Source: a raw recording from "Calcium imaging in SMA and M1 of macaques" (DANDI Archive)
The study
The authors expressed the calcium indicator GCaMP6f from AAVs, preferentially in projection neurons, in deep layers of the supplementary motor area (SMA) or primary motor cortex (M1) of four rhesus macaques. They imaged the neurons through an implanted gradient-index lens with a head-mounted one-photon miniscope, at rest or during reaching to touchscreen targets.

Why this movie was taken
It is one of many recordings collected to compare activity between rest and reaching and to examine synchrony and sequences. Here awake female macaque Q, 5 years old, is at rest with no task or stimulus; SMA is imaged. GCaMP6f brightens as calcium rises with firing. Left: raw fluorescence, mostly out-of-focus glow. Right: same field as dF/F, diffuse background removed, above each pixel's 25th percentile in the clip, asinh scale 0 (black) to +5.3% (white); active neurons appear as bright spots, fine speckle is noise, and tissue movement can outline vessels or steady spots. The 200 frames span 0-59.7 s, about 0.3 s apart, each averaging 3 raw frames (10 Hz), so fast changes are blurred. The excerpt was placed around one randomly chosen event from the authors' table. Motion and bleaching are uncorrected; scale is not recorded; orientation may be changed.

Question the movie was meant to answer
Which neurons, if any, change in calcium at rest, when, and are changes in different cells related in time?

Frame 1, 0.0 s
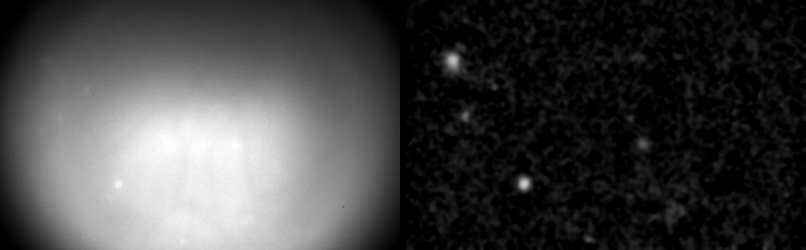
The neurons here are probably mostly deep-layer projection neurons of the supplementary motor area, whose axons in primates reach targets such as M1, striatum, brainstem and spinal cord. SMA helps prepare and sequence movements, but its cells also fire without a task. Each spike opens voltage-gated calcium channels; calcium binds the calmodulin part of GCaMP6f and the indicator brightens, then dims over several hundred milliseconds as pumps and exchangers clear the calcium. Bursts therefore show better than single spikes, and 0.3 s averaging hides spike order. The recording asks which cells fire in a resting animal, and whether they do so together.

At the start, activity is sparse: two well-separated neurons are clearly above their own low-calcium levels, one near the lateral edge of the field and one closer to its centre. The latter is also a distinct spot in raw fluorescence, so it probably holds much indicator or stays calcium-rich. A weaker spot between them and another across the field may be modestly active or slightly defocused cells. Most of the field is at noise level, though silent, unlabelled and deeper neurons would all look dark. One frame cannot show whether these signals are rising or decaying, so their coincidence is not yet evidence of coupling.

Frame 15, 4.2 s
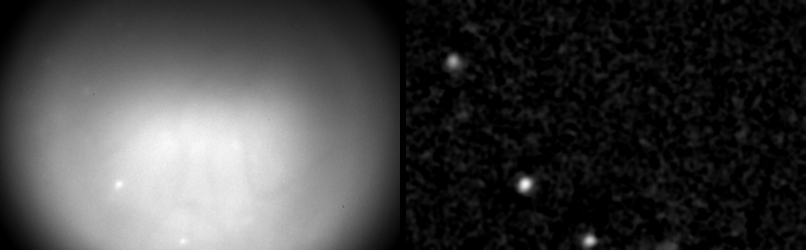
Several neurons raise their calcium early on, but soon follow separate schedules. The bright cell nearer the centre starts a strong rise between 0.6 and 1.2 s, stays high until about 2.7 s, then declines; its raw fluorescence roughly doubles its excess over the surroundings and follows the same course. GCaMP6f would normally fade noticeably over that second, so the cell probably kept spiking. A neuron at the lower edge and a broader patch further along that edge, perhaps a defocused cell, begin rising within the same first second. The patch then fades, while the lower-edge cell climbs in further steps near 2 and 3 s and levels off from about 3.3 s.

Meanwhile the neuron near the lateral edge dims until about 3.9 s, suggesting its earlier firing had eased, and starts to brighten again at 4.2 s. A nearly quiet cell near it fires a brief transient, abrupt at 2.4 s, half gone about 0.8 s later and absent by 4.2 s, as expected from a short burst.

The overlapping first rises could reflect shared input, but one instance may be chance, and neither lateral cell joins it. Opposite changes in different cells make bleaching or whole-field movement an unlikely explanation.

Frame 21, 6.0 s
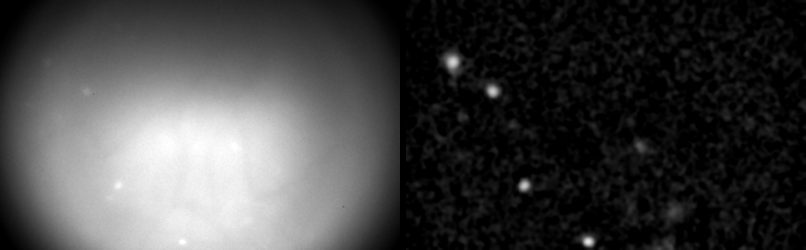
Activity is being recruited across the field. The neuron near the lateral edge, which had been dimming, starts a new calcium rise at 4.2 s, peaks near 5.1 s and is only slightly lower at 6.0 s, suggesting renewed, sustained spiking. All bright cells briefly smear in the same direction at 4.5-4.8 s, so the tissue probably moved, but this neuron stays brighter once its outline is compact again.

A neuron between it and the central cell is at noise level at 5.7 s and bright at 6.0 s, also appearing in raw fluorescence. Such a fast rise fits a burst, and its position shows it is the cell that fired at 2.4 s. On the opposite side, two faint patches, perhaps defocused neurons, emerge at 5.7-6.0 s. The diffuse glow of the whole field also recovers by 3-4% between 4.8 and 6.0 s. That may be calcium in out-of-focus cells and neuropil rising with the patches, but movement or blood volume could also shift it.

These near-coincident onsets hint at shared input, though one instance could be chance. The central cell declines overall and the lower-edge cell stays active, so any shared drive is selective.

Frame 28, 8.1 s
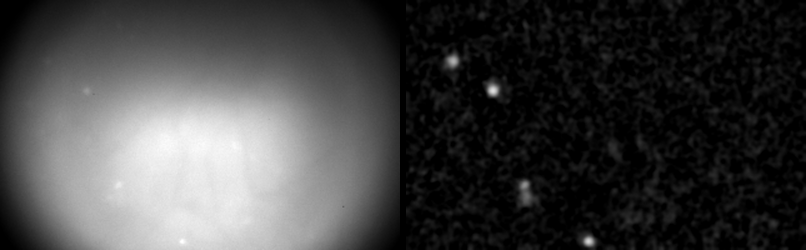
Activity passes between individual cells rather than spreading across the field. The neuron recruited at 6.0 s, between the lateral-edge and central cells, keeps rising until about 6.9 s and has lost some 40% of that peak by 8.1 s, more than the compressed dF/F display suggests. This fade is still more than twice as slow as after its short burst at 2.4 s, so it probably kept firing at a lower rate. The lateral-edge neuron, which rose before it, meanwhile declines, so the two overlap without sharing a time course.

Right beside the slowly fading central cell, a second source appears faintly at 6.6 s, is bright by 7.2 s and wanes by 8.1 s. Because it rises while its neighbour falls, and both stay separate, it is probably a different neuron rather than a shifted image; its broader outline suggests it lies slightly out of focus.

Across the field, the faint patches fade, though another flares beside one of them at 6.3-6.6 s. The lower-edge cell stays active throughout. Closely spaced neurons can thus follow different schedules, which weakens the hint of common drive.

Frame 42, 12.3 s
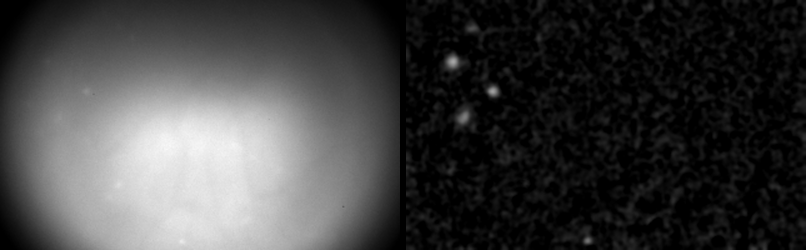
Activity narrows to the cells near the lateral edge as the central neuron falls quiet and the lower-edge cell weakens. The central cell's close neighbour fades to near-noise by about 11 s and the central cell by about 12 s, while the lower-edge cell dims steadily but is still weakly active at 12.3 s. These declines last seconds, longer than GCaMP6f's own decay after one burst, so firing probably tapered off rather than stopping abruptly.

The lateral-edge neuron brightens again by 9.6 s. The neuron between it and the centre dips at 9.6 s, then rebounds sharply at 10.2 s before declining, which fits a fresh burst on top of residual calcium. The lateral-edge cell also rose first at 4.2-6.0 s, so this order has now occurred twice. But the lead was nearly two seconds then and about half a second now, and the second neuron's burst at 2.4 s had no such lead, so shared drive is possible but a fixed sequence is not supported.

A further neuron beside this pair emerges faintly at 10.8 s and is clear, though broad, at 12.3 s, with a weak raw spot; it is probably slightly defocused. Another weak source, beyond the lateral-edge cell, appears at 12.3 s.

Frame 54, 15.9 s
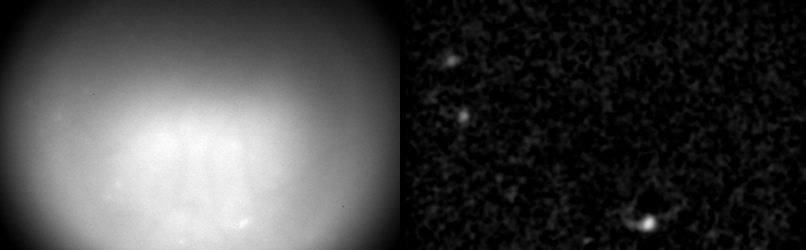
Activity shifts from the lateral-edge group to a different neuron on the opposite side of the lower-edge cell. This neuron is barely above noise at 14.7 s, clear at 15.3 s and the brightest source by 15.9 s, when it also stands out in raw fluorescence. Calcium still climbing over more than half a second suggests repeated spiking rather than one spike. Faint vessel-like outlines nearby at 12.9-14.7 s suggest slight tissue movement, but they fade as this compact source brightens, so motion alone is unlikely to explain it.

Near the lateral edge, the broad neuron peaks around 13.5-14.1 s while the neuron recruited at 6.0 s fades to noise by 15.3 s and the lateral-edge cell dims gradually. The weak source beyond the lateral-edge cell brightens near 12.6 s and again near 14 s, then fades. These neighbours therefore keep separate schedules. The new rise overlaps their declines, but one occurrence does not show a handover. The lower-edge cell remains weakly active until about 15.3 s.

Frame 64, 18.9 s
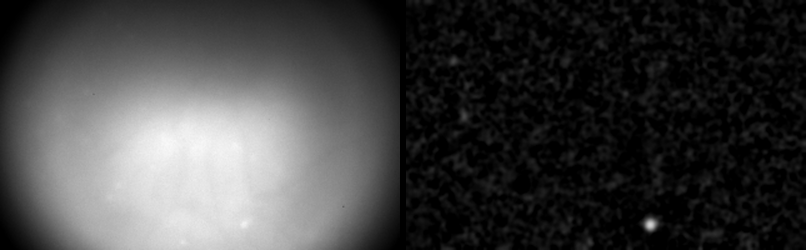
A single neuron now dominates the field as the lateral-edge group quiets. The cell that began rising near 15 s keeps gaining calcium to a peak around 16.5-16.8 s, with a matching bright spot in raw fluorescence, then loses nearly half of that by 18.9 s. Its rise of more than a second fits a sustained spike train, and the slow decline probably reflects tapering firing plus clearance of a large calcium load.

Faint arms extend from this cell as its calcium climbs, are clearest at 16.2-16.5 s, shorten on one side by 16.8 s and are gone by about 17.1-17.4 s, while the soma is still close to its peak. Light scattered from the soma would persist with it, so dendrites, which generally clear calcium faster, are more likely. Vessel-like outlines appeared here earlier, however, so slight tissue movement is not excluded.

The broad neuron and lateral-edge cell both sink to near-noise by 18.9 s. No other clear onset follows the peak, so this burst recruits no visible partners.

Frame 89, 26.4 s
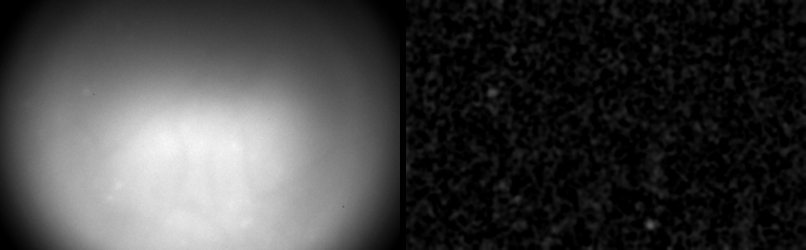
The SMA population is at its quietest so far, with one neuron winding down and another firing a short, separate burst. The neuron that peaked near 16.5 s brightens briefly again near 19.5 s, loses most of its signal by 23.4 s, then rises slightly at about 24.0 s and lingers at a low level to 26.4 s. GCaMP6f normally clears much faster than this, and fading alone would not produce the small rebounds, so the cell probably keeps firing at a low rate.

The neuron recruited at 6.0 s fires abruptly: it is at noise level at 24.3 s, bright at 24.6 s with a faint raw spot, and faint again by 26.4 s. This brief transient fits a short burst. It follows the other neuron's small rise by about half a second, but that pairing is weak and seen once, so nothing firmly links the two.

The lateral-edge and broad neurons stay near noise, so nearby activity does not recruit them here.

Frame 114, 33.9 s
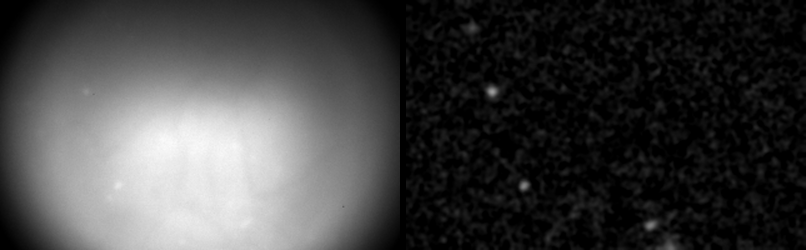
The quiet spell ends as several SMA neurons fire again, two of them repeatedly at about the same time. The central cell gives an abrupt transient at 26.7 s, has nearly faded by 29.1 s, then is very bright by 29.7-30.0 s, with a clear raw-fluorescence spot, which fits a stronger burst. It dims by 32.7 s and brightens slightly at 33.6 s. A faint lobe beside it at 30.0 s is too weak to assign to its close neighbour.

The neuron that peaked near 16.5 s rises with it each time: at 26.7-27.3 s, at 28.8-30.0 s, when it starts about half a second before the central cell, and slightly at 33.6 s. The broad lower-edge patch seen in the first seconds also returns at 33.3-33.9 s. Three overlaps make shared input plausible, but the leader changes, and these cells did not rise together at 16 s.

The neuron recruited at 6.0 s is at noise level until 31.2 s, bright by 31.5-31.8 s and still clear at 33.9 s, suggesting repeated spiking; neither of the paired cells rises with it. The lateral-edge cell stays silent throughout, so it does not lead this burst, which argues against a fixed order. A weaker source beyond it flickers faintly near 31 s and 33.9 s.

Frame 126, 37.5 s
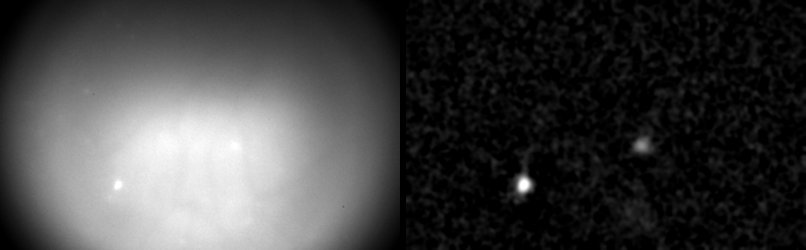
Two well-separated SMA neurons ramp up as the previously active group falls silent. A broad source across the field, where a faint patch showed at 0 and 6.0 s, is at noise level at 34.5 s, faint at 35.1 s and clear by 35.7 s. It peaks near 36.9 s, with a raw-fluorescence spot, and is slightly weaker at 37.5 s. It is probably a slightly defocused neuron that kept spiking for more than a second.

The central cell stays weakly active until 35.7 s, then climbs in steps to saturate the display at 37.5 s, when its raw spot is also much brighter. Such stepwise accumulation fits an intensifying spike train. It starts more than a second after the broad source and is still rising as that source eases, so any shared drive is not acting on both simultaneously. A faint process-like streak beside it at 37.5 s could be a dendrite or a vessel.

Meanwhile the neuron recruited at 6.0 s fades by 36.9 s, as do the broad lower-edge patch and the neuron that peaked near 16.5 s. That last cell had risen with the central cell at 26.7, 30.0 and 33.6 s but does not join it now, so their co-activity is not obligatory.

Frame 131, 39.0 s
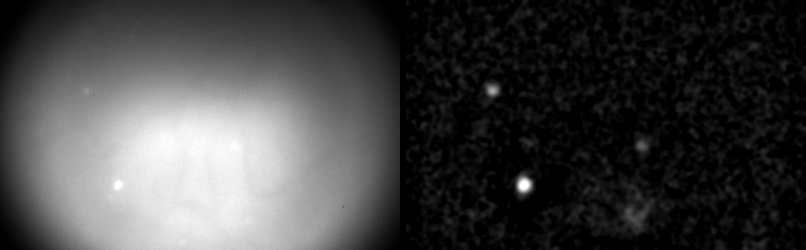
The central neuron keeps its calcium high while a second cell near the lateral edge begins firing. The central soma saturates the display from 37.5 to 39.0 s, and its raw fluorescence barely falls over that time. GCaMP6f would normally dim after one burst, so the cell probably kept spiking.

The streak beside it is longest at 37.8 s, weak by 38.4 s and gone by 39.0 s, while the soma remains almost as bright. That fits a dendrite, whose small volume clears calcium quickly, better than light scattered from the soma, but slight movement of tissue or a vessel is not excluded.

The broad neuron across the field fades gradually, consistent with its firing tapering off. The newly active neuron, the one recruited at 6.0 s, is near noise at 38.4 s, clear at 38.7 s and brighter at 39.0 s. Its onset trails the central cell's climb by several seconds, giving no sign of a shared trigger. A diffuse patch toward the lower edge strengthens as the glow of the whole field rises by one to two percent, perhaps from defocused cells, neuropil or movement.

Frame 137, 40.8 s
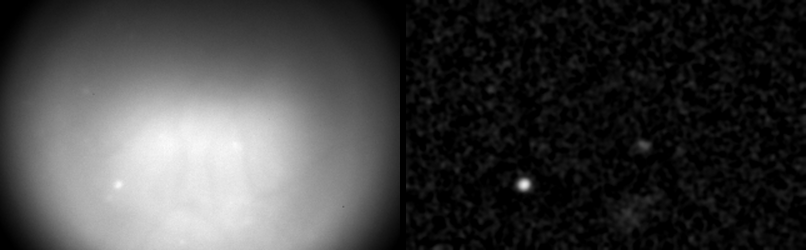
The active SMA neurons are all winding down, and no new cell joins in. The neuron near the lateral edge is brightest at 39.0 s, falls steadily and is almost at noise by 40.8 s. A rise of roughly half a second followed by a smooth fade over one to two seconds is what GCaMP6f would show after one short burst, with pumps and exchangers clearing the calcium.

The central neuron declines more slowly. It saturates the display until about 39.6 s, then shrinks and dims but is still strong at 40.8 s, and its raw-fluorescence spot weakens in parallel. It probably shifted from sustained firing to a lower rate around 39-40 s, although a large calcium load also takes longer to clear, and the compressed display scale understates its loss.

The broad neuron across the field stays weakly bright with little further decline, suggesting occasional spikes. The diffuse patch toward the lower edge fades after 39.3 s. These declines overlap, but their different rates give no evidence of a common shut-off.

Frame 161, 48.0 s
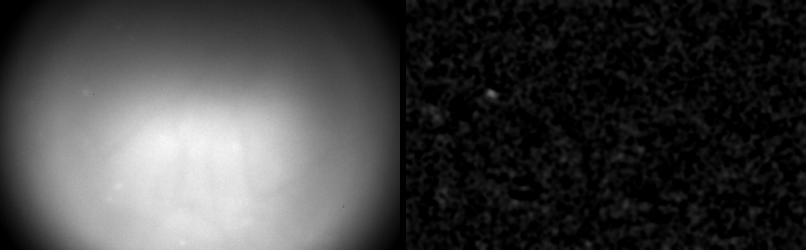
The central neuron runs down to near-silence while a neuron near the lateral edge fires a separate burst. The central soma dims steadily from 40.8 s, is weak by 45.6 s and is almost at noise by 46.8 s, with its raw spot weakening too. No rebound is seen in this fade, which is slower than after its short burst at 26.7 s, so firing probably tapered off, with clearance of the large calcium load prolonging the tail. Dark flanks around its faint remnant at 48.0 s suggest slight tissue movement, so that last level is uncertain.

The lateral neuron, the same cell that fired at 38.7-39.0 s, is at noise at 45.0 s and bright by 45.3-45.6 s, with a raw spot. It dims by 46.8 s and persists to 48.0 s. This fade is much like the one after its previous burst, so one short burst could explain most of it; a slight hold near 47-48 s could be a few further spikes or movement. The central cell keeps fading through this onset, so they share no obvious trigger here. A faint source nearer the edge at 46.8-48.0 s may be another weakly active cell.

The broad neuron across the field is near noise by 43.2 s, and the broad lower-edge patch brightens only faintly around 45-46 s.

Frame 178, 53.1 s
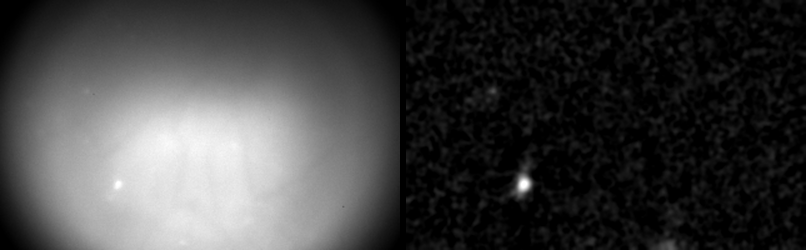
The central neuron breaks its silence with an abrupt, strong burst. It is at noise level through 52.2 s, yet by 53.1 s it saturates the display and stands out sharply in raw fluorescence. This is faster than its stepwise climb at 35.7-37.5 s, so many spikes were probably packed into less than a second. Faint extensions from the soma again accompany strong firing, as at 37.5 s, and are already clear at 52.8 s before the soma peaks, which favours a dendrite over scattered light, though movement could contribute.

Earlier, the lateral neuron fades to near-noise by 48.9-49.8 s, fires again at 50.1 s and decays smoothly to a faint trace at 53.1 s, as expected after a short burst. A broad, probably defocused source across the field, at the site of one of the faint patches of 5.7-6.0 s, is clear at 51.3 s and fading by 52.2 s, so it overlaps this decay without sharing its onset. The lower-edge cell is weakly active again from about 49 s.

The broad patch at the lower edge rises with the central burst at 52.5-53.1 s. It also rose with the central cell in the first second and at 33.6 s, so some shared input to these two is plausible, although several central bursts occurred without it.

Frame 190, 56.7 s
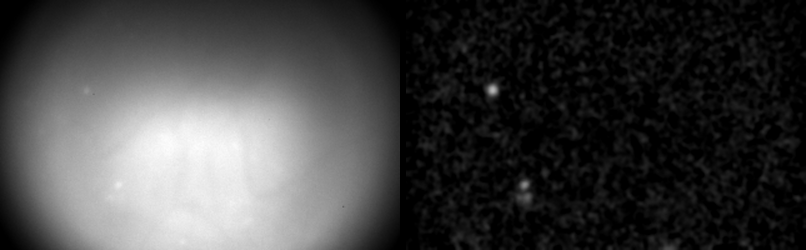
The central neuron winds down from its burst while its close neighbour becomes active. The soma loses much of its signal between 53.1 and 54.9 s, then fades more slowly and is still visible at 56.7 s. The early drop fits calcium clearance after dense spiking, and the slow tail suggests a few later spikes. The extension on its far side from the neighbour is gone by 53.7 s, when the soma is still brighter than it was at 52.8 s with the extension visible. Scattered light should not behave this way, so a fast-clearing dendrite is more likely.

The neighbour is distinct by 54.3 s and holds a fairly steady, broad signal to 56.7 s. Spillover should shrink as the soma dims, so this is probably separate firing. It also rose during the central cell's decline near 6.6 s, a repeat that hints at a local link but does not prove one.

The lateral neuron is near noise through 56.1 s and bright, with a raw spot, at 56.4-56.7 s, fitting a new burst. Its last six bursts, from 24.6 s on, are 4.8 to 7.2 s apart, fairly even spacing. Its earlier bursts were closer together and followed by a long pause, so this is not yet a rhythm. The lower-edge patch mostly fades by 55.5 s.

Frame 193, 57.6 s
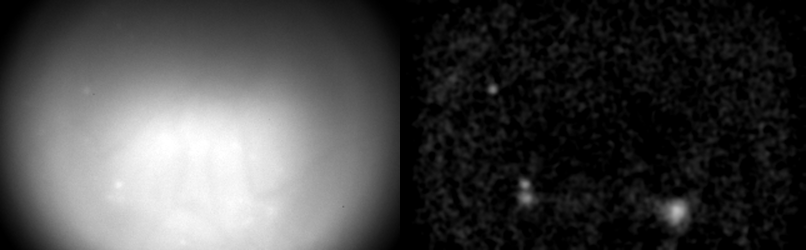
A broad neuron across the field starts a strong calcium rise as the lateral neuron's burst dies away. This source, at the site that was active at 51.3 s and faintly near 5.7 s, is only a hint at 57.0 s, clear at 57.3 s and brighter still at 57.6 s, when a soft spot also appears in raw fluorescence. A climb spanning at least two samples suggests repeated spiking rather than one spike, and its wide, blurred outline fits a soma slightly out of focus, perhaps with some surrounding neuropil.

The diffuse glow of the whole field climbs by about 4% from 56.4 to 57.6 s, the strongest such surge so far. Summed calcium in out-of-focus cells and neuropil could do this, which would make the broad neuron part of a wider activation, but movement toward or away from focus or a change in blood volume could also brighten the glow.

The lateral neuron falls steadily from 56.7 s, as GCaMP6f would after a short burst. The central cell stays weakly active, while its close neighbour strengthens at 57.6 s and now outshines it, which supports separate firing rather than spillover. That increase overlaps the broad cell's rise and the glow, but the neighbour was already active, so this is weak evidence for shared input.

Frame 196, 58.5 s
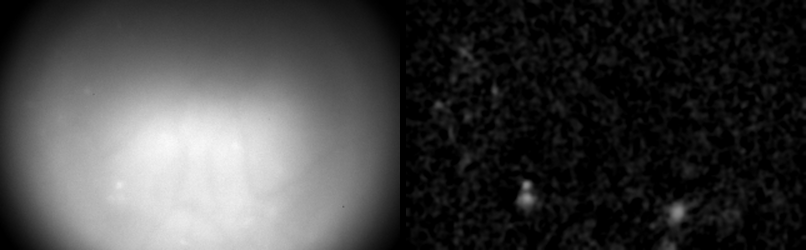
The broad neuron's burst is already ending, so its firing was brief. Its calcium is highest at 57.6-57.9 s and then falls through 58.5 s, while the soft spot in raw fluorescence fades. A rise of roughly half a second followed by immediate decay fits a short cluster of spikes cleared by pumps and exchangers. The glow of the whole field falls back over the same second, and the dim halo around the soma shrinks faster than its core. Fine processes or neuropil may clear calcium sooner, but scattered light sinking below the noise would look the same.

The lateral neuron completes its decay and is almost at noise by 58.5 s. The central cell and its close neighbour barely change, so the neighbour probably keeps spiking and does not follow the broad cell down, which weakens the hint of shared input. The lower-edge patch brightens again, most clearly at 58.2 s. Weak spots near the lateral edge rise above their earlier noise at 58.2-58.5 s, so two cells there are probably starting to fire.

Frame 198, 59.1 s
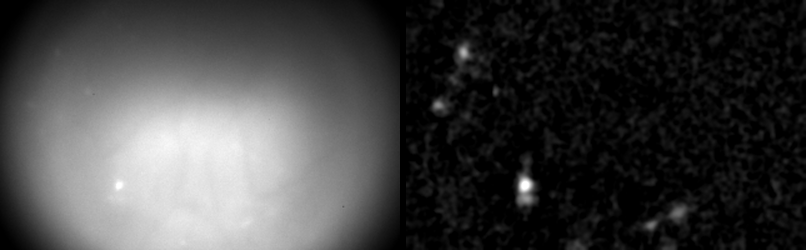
Several SMA neurons fire within the same second, one of the closest groups of onsets so far. The central neuron brightens by 58.8 s and saturates the display at 59.1 s, with a much stronger raw spot, so it is probably firing a dense new burst. Two cells near the lateral edge, already rising at 58.5 s, climb further over the same samples; neither lies where the lateral-edge cell of the first seconds was. Beside the fading broad neuron, the cell that peaked near 16.5 s emerges again.

That cell also rose with the central neuron near 27, 30 and 33.6 s, and the lower-edge patch brightened just before this burst as it had around two or three earlier ones. Shared input to this subset is therefore plausible, but 0.3 s averaging hides the spike order, the order of rise varies, and some overlap is expected by chance. Any drive is selective: the central cell's close neighbour barely changes, the broad neuron keeps decaying and the recently bursting lateral neuron stays faint. These differing changes also argue against movement.

The extension on the central soma's far side from its neighbour returns at 59.1 s, as at 53.1 s. This recurrence with strong firing favours a dendrite.

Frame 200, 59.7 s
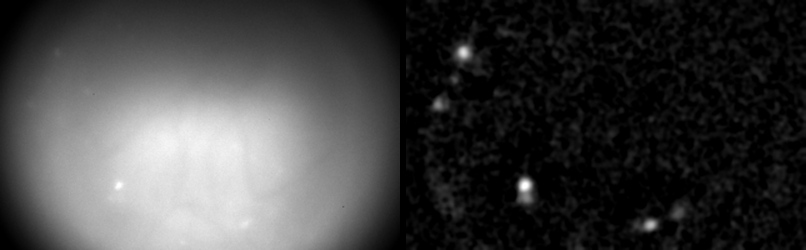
The cells that began firing together now diverge, so any shared input did not impose a common time course. The central neuron's burst is probably already easing: its soma still saturates the dF/F display at 59.7 s, but its raw spot weakens from 59.1 s. Its far-side extension is already much weaker at 59.4 s, when the soma's raw signal has hardly changed, as a fast-clearing dendrite would be and scattered light would not.

By contrast, the cell that peaked near 16.5 s climbs through both samples, suggesting repeated spiking, while the broad neuron beside it keeps decaying. One of the two lateral-edge cells also brightens, while the other holds roughly steady. The central cell's close neighbour dims only slightly.

Across this minute at rest, about a dozen SMA sources change their calcium, several in repeated bursts. The central cell and the 16.5 s neuron often rise within a second of each other, whereas the lateral neuron keeps its own schedule. Brief, selective co-activation is plausible; a fixed sequence is not evident, and showing coupling would need more repeats and finer timing.

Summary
SMA neurons fired sparsely and repeatedly while the monkey rested. Spikes let calcium in, GCaMP6f brightened, and clearance dimmed it, so longer signals probably mark continued firing. Two neurons were bright at 0 s; a lower-edge cell and others near the lateral edge joined over the first 14 s. A cell on the far side of the lower edge dominated near 16.5 s, lingered at a low level and fired again near 27, 30, 33.6 and 59 s. After a lull, the central neuron fired at 26.7, 29.7, 33.6, 36-37.5, 53 and 59 s. The lateral neuron recruited at 6.0 s (first seen firing at 2.4 s) gave shorter bursts at 24.6, 31.5, 38.7, 45.3, 50.1 and 56.4 s. Several cells became active together around 59 s, then diverged.

Positions separate cells that are easily confused: the broad neurons of 36 s and 57.6 s are different, and the two lateral-edge cells active at the end are not the one bright at 0 s, which was at noise level from about 24 s until the last second or two.

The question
Partly answered. The movie clearly shows individual neurons changing calcium at rest, about a dozen sources in all. Most onsets were staggered, and an early apparent order between two lateral cells (4.2-6.0 and 9.6-10.2 s) was absent at 2.4 s and in all later bursts. Some relations are suggestive: four of the six rises of the 16.5 s neuron, and four of the five of the broad lower-edge patch, began within about a second of a rise in the central cell, more than shifting the events in time would usually give. The leader varied, these pairs were picked after the fact, and the lateral neuron never fired within a second of the central cell. Averaging over 0.3 s, uncorrected motion and few events prevent a firm test. There was no volley of the resolved cells, but the diffuse glow of the whole field rose by a few percent at times, most at 57.6 s. That could be out-of-focus neuronal activity, movement or blood volume, so field-wide synchrony cannot be excluded.

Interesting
1. The central cell, the 16.5 s neuron and the lower-edge patch often rose within a second of each other, yet each also rose alone. They may receive a common input that is gated or only sometimes strong. Confidence is low to moderate. Test: compare event coincidences with time-shifted data over the full recording, after motion correction and removal of the glow.

2. Faint extensions from the central soma appeared with strong firing (37.5, 53.1 and 59.1 s) and faded within about a second while the soma stayed bright; the 16.5 s neuron showed similar arms. Scattered light should have followed the soma, so they are probably dendrites clearing calcium faster. Confidence is moderate, because movement could still contribute. Test: two-photon imaging with motion correction, and tracing of the labelled cell.

3. The lateral neuron's last six bursts were 4.8-7.2 s apart, a fairly even spacing. Intrinsic excitability, slow changes in arousal or small movements could pace them. Confidence is low with five intervals and a less regular start. Test: analyse burst intervals in longer recordings with electrophysiology, pupil, breathing and muscle measurements.

